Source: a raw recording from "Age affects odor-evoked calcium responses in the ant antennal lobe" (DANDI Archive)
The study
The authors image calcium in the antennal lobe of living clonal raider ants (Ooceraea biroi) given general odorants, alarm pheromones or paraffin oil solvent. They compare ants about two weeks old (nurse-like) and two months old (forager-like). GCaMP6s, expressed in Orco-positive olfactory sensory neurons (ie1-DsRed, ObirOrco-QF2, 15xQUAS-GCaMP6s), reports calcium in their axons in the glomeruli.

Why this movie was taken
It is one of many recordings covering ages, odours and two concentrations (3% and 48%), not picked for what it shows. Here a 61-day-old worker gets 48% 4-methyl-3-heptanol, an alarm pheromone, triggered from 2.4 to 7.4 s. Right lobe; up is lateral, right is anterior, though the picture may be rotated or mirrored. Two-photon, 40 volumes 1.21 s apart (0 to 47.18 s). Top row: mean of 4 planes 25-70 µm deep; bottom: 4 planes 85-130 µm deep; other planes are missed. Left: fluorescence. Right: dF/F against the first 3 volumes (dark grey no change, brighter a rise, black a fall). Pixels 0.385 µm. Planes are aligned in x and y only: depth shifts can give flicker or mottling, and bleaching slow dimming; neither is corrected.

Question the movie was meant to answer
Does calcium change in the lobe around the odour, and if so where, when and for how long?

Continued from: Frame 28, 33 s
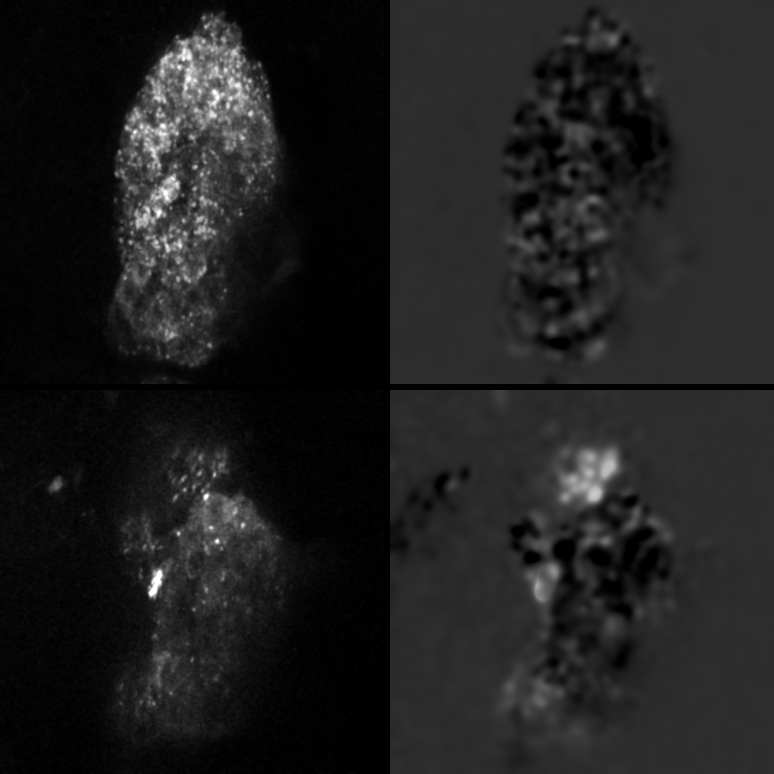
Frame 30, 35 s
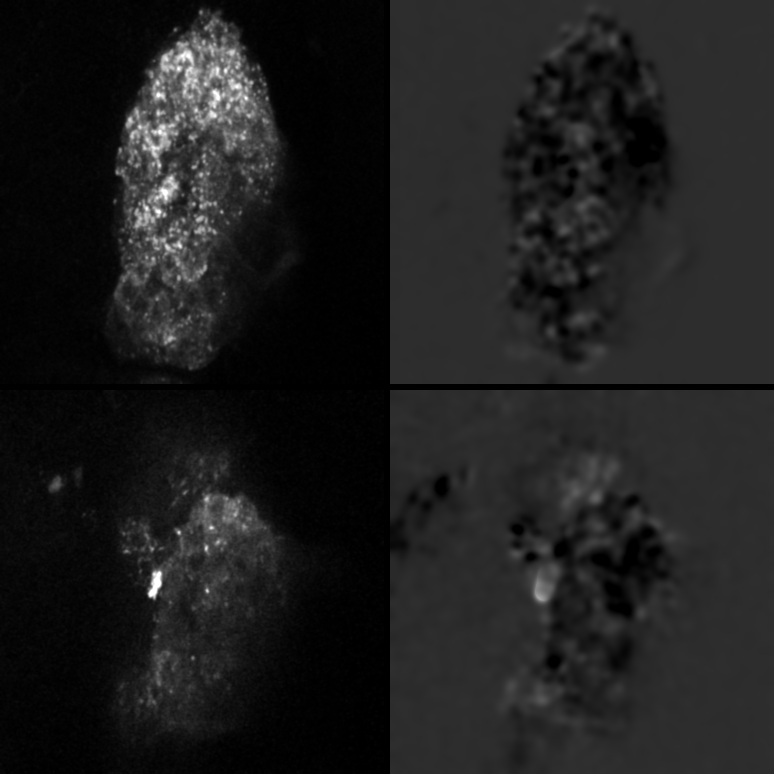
The brain probably keeps jittering in depth almost 28 s after the pulse ended, while the probable responding glomerulus on the deep anterior side still shows raised calcium. It stands about 47% above its surroundings at 34 s and 34% at 35 s. The puncta beyond the deep lobe's lateral end change far more over the same volumes: they lose about a third of their dF/F by 34 s, then most of the rest by 35 s, blurring as they fade. After a burst, GCaMP6s should fall fastest at first, so this accelerating loss better fits terminals leaving the imaged planes, unless firing lasted until 34 s. The posterior-medial fibres also dim at 35 s, while the intense cluster's rise fills in from its rim, repeating the earlier pairing.

The superficial lobe changes sooner: its curved medial loss is gone by 34 s, so that was displacement too. Its planes may simply have been scanned at a different phase of the movement, or the tissue may deform unevenly. The strong loss on its anterior flank persists throughout, probably reflecting a held displacement and bleaching, although lower resting calcium there cannot be excluded.

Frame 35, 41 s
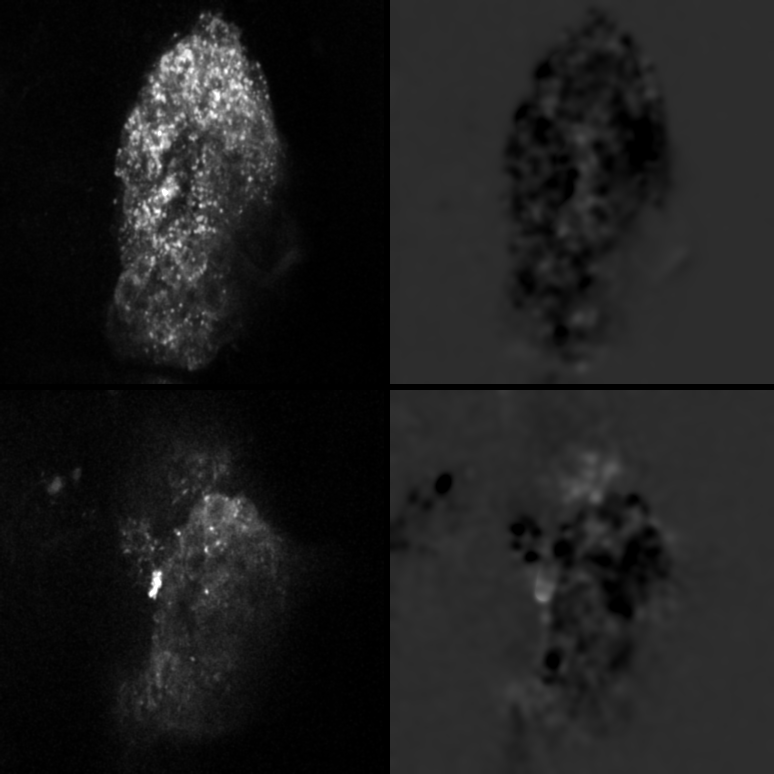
The probable responding glomerulus on the deep anterior side stays raised until 36 s, then loses more than half its rise within one volume, about 30 s after the pulse ended. It falls from about 57% above its surroundings to 24% at 38 s and stays near 20-26% through 41 s, its own fluorescence back near baseline. The puncta beyond the deep lateral end fade at the same moment, so part of this loss is probably a shift in depth; calcium may also have been declining, and the two cannot be separated.

Those puncta brighten sharply at 36 s, fade at 38 s, fall to or slightly below baseline by 39 s, then partly return by 41 s. After a spontaneous burst, GCaMP6s should relax slowly toward rest, so this quick loss again favours terminals leaving the imaged planes. The posterior-medial fibres peak with the puncta at 36 s but stay dim when these return, so the two ends are not rigidly coupled, perhaps because the tissue tilts.

The superficial medial neuropil forms its strongest arcs and losses at 38 s, then softens by 41 s, leaving a broad, weak loss. Bleaching may contribute, but lower resting calcium cannot be excluded.

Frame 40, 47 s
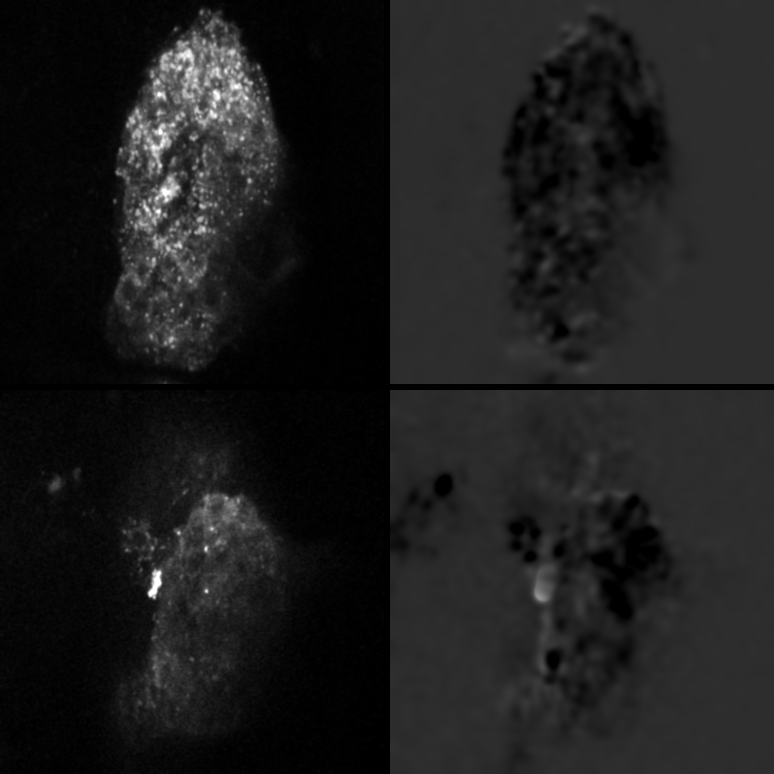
The probable responding glomerulus on the deep anterior side approaches its resting state as the recording ends, almost 40 s after the pulse. It remains about 20% above its surroundings until 46 s and 13% at 47 s, while its own fluorescence has slipped slightly below baseline along with the dimming neuropil. The anterior-edge patch has essentially gone.

The brain probably still jitters in depth. The puncta beyond the deep lobe's lateral end fade slightly to 44 s, nearly vanish at 45 s, partly return at 46 s and weaken again by 47 s. The losses on the superficial anterior flank and in the deep anterior-lateral neuropil persist, while the rest of the superficial mottling changes only in texture. A held displacement plus bleaching probably explains this, although lower resting calcium cannot be excluded.

The pheromone therefore probably raised input in one or two of the sampled glomeruli, and strong, lobe-wide input looks unlikely. The response may be underestimated, since the glomerulus may lie partly outside the imaged planes, and other weak responses could be hidden by movement, averaged away or lie in unsampled depths.

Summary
Olfactory sensory neurons carry odour signals from the antenna to glomeruli, where spikes let calcium into their terminals. GCaMP6s therefore reports the lobe's input, before projection neurons and local interneurons process it. At 0 s the axons show resting fluorescence: dense superficial puncta around a dimmer core, with fainter deep neuropil.

From 2 to 6 s no convincing input appears. At about 7 s, as the pulse ends, a glomerulus-sized spot on the deep lobe's anterior side begins to rise, with a fainter patch at the nearby anterior edge. The spot stays about 30-65% above its surroundings from 10 to 36 s, drops at 38 s and is only 13% above them at 47 s. It is probably an odour response.

The brain probably moves in depth throughout. Puncta beyond the deep lateral end appear and vanish, often within one volume, and are strong at 33 s and 36 s. Superficial arcs come and go at 16-17, 29 and 38 s, and a patch at the superficial medial edge from 7 s follows the lobe's border until it breaks up by 29 s. By 47 s losses persist on the anterior side of both depths, probably from displacement plus bleaching.

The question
Yes, probably, but weakly and locally. Calcium rises in one spot on the deep anterior side, and perhaps a second at the edge, starting about 5 s after the odour trigger and lasting roughly 30 s. Three things support this: the spot stays in place while the tissue around it shifts and dims; the same ant given the same pheromone in another recording shows a stronger pair of rises at the matching places; and with isopropanol this ant shows no rise there. Its size and duration are uncertain because depth movement modulates it, especially at 13 and 38 s. The more striking changes, the superficial medial patch and the deep lateral puncta, are better explained by movement; a similar medial patch also forms with isopropanol. No lobe-wide rise is seen.

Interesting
1. The responding spot stays raised long after the 5 s pulse. Odour may linger near the antenna, or calcium may clear slowly; in flies some sensory axons also stay active after an odour ends [PMC5960692]. Confidence in the cause is low. Measuring odour at the antenna while recording the sensory neurons' spikes could separate these.

2. The deep lateral puncta and posterior-medial fibres often brighten together (33 and 36 s), but not always (41 s). The brain may tilt with pumping or muscle activity. Movement is likely, its source a guess. Faster volumes with a calcium-insensitive fluorophore and video of the ant's body could test this.

3. Partial rings appear in the superficial medial neuropil at 16 s. Sensory axons may end mainly in glomerular rims, as in honeybees [PMC4148592]. Confidence is moderate to low. A fine-step stack of labelled axons with synaptic and glial staining would show their arrangement.

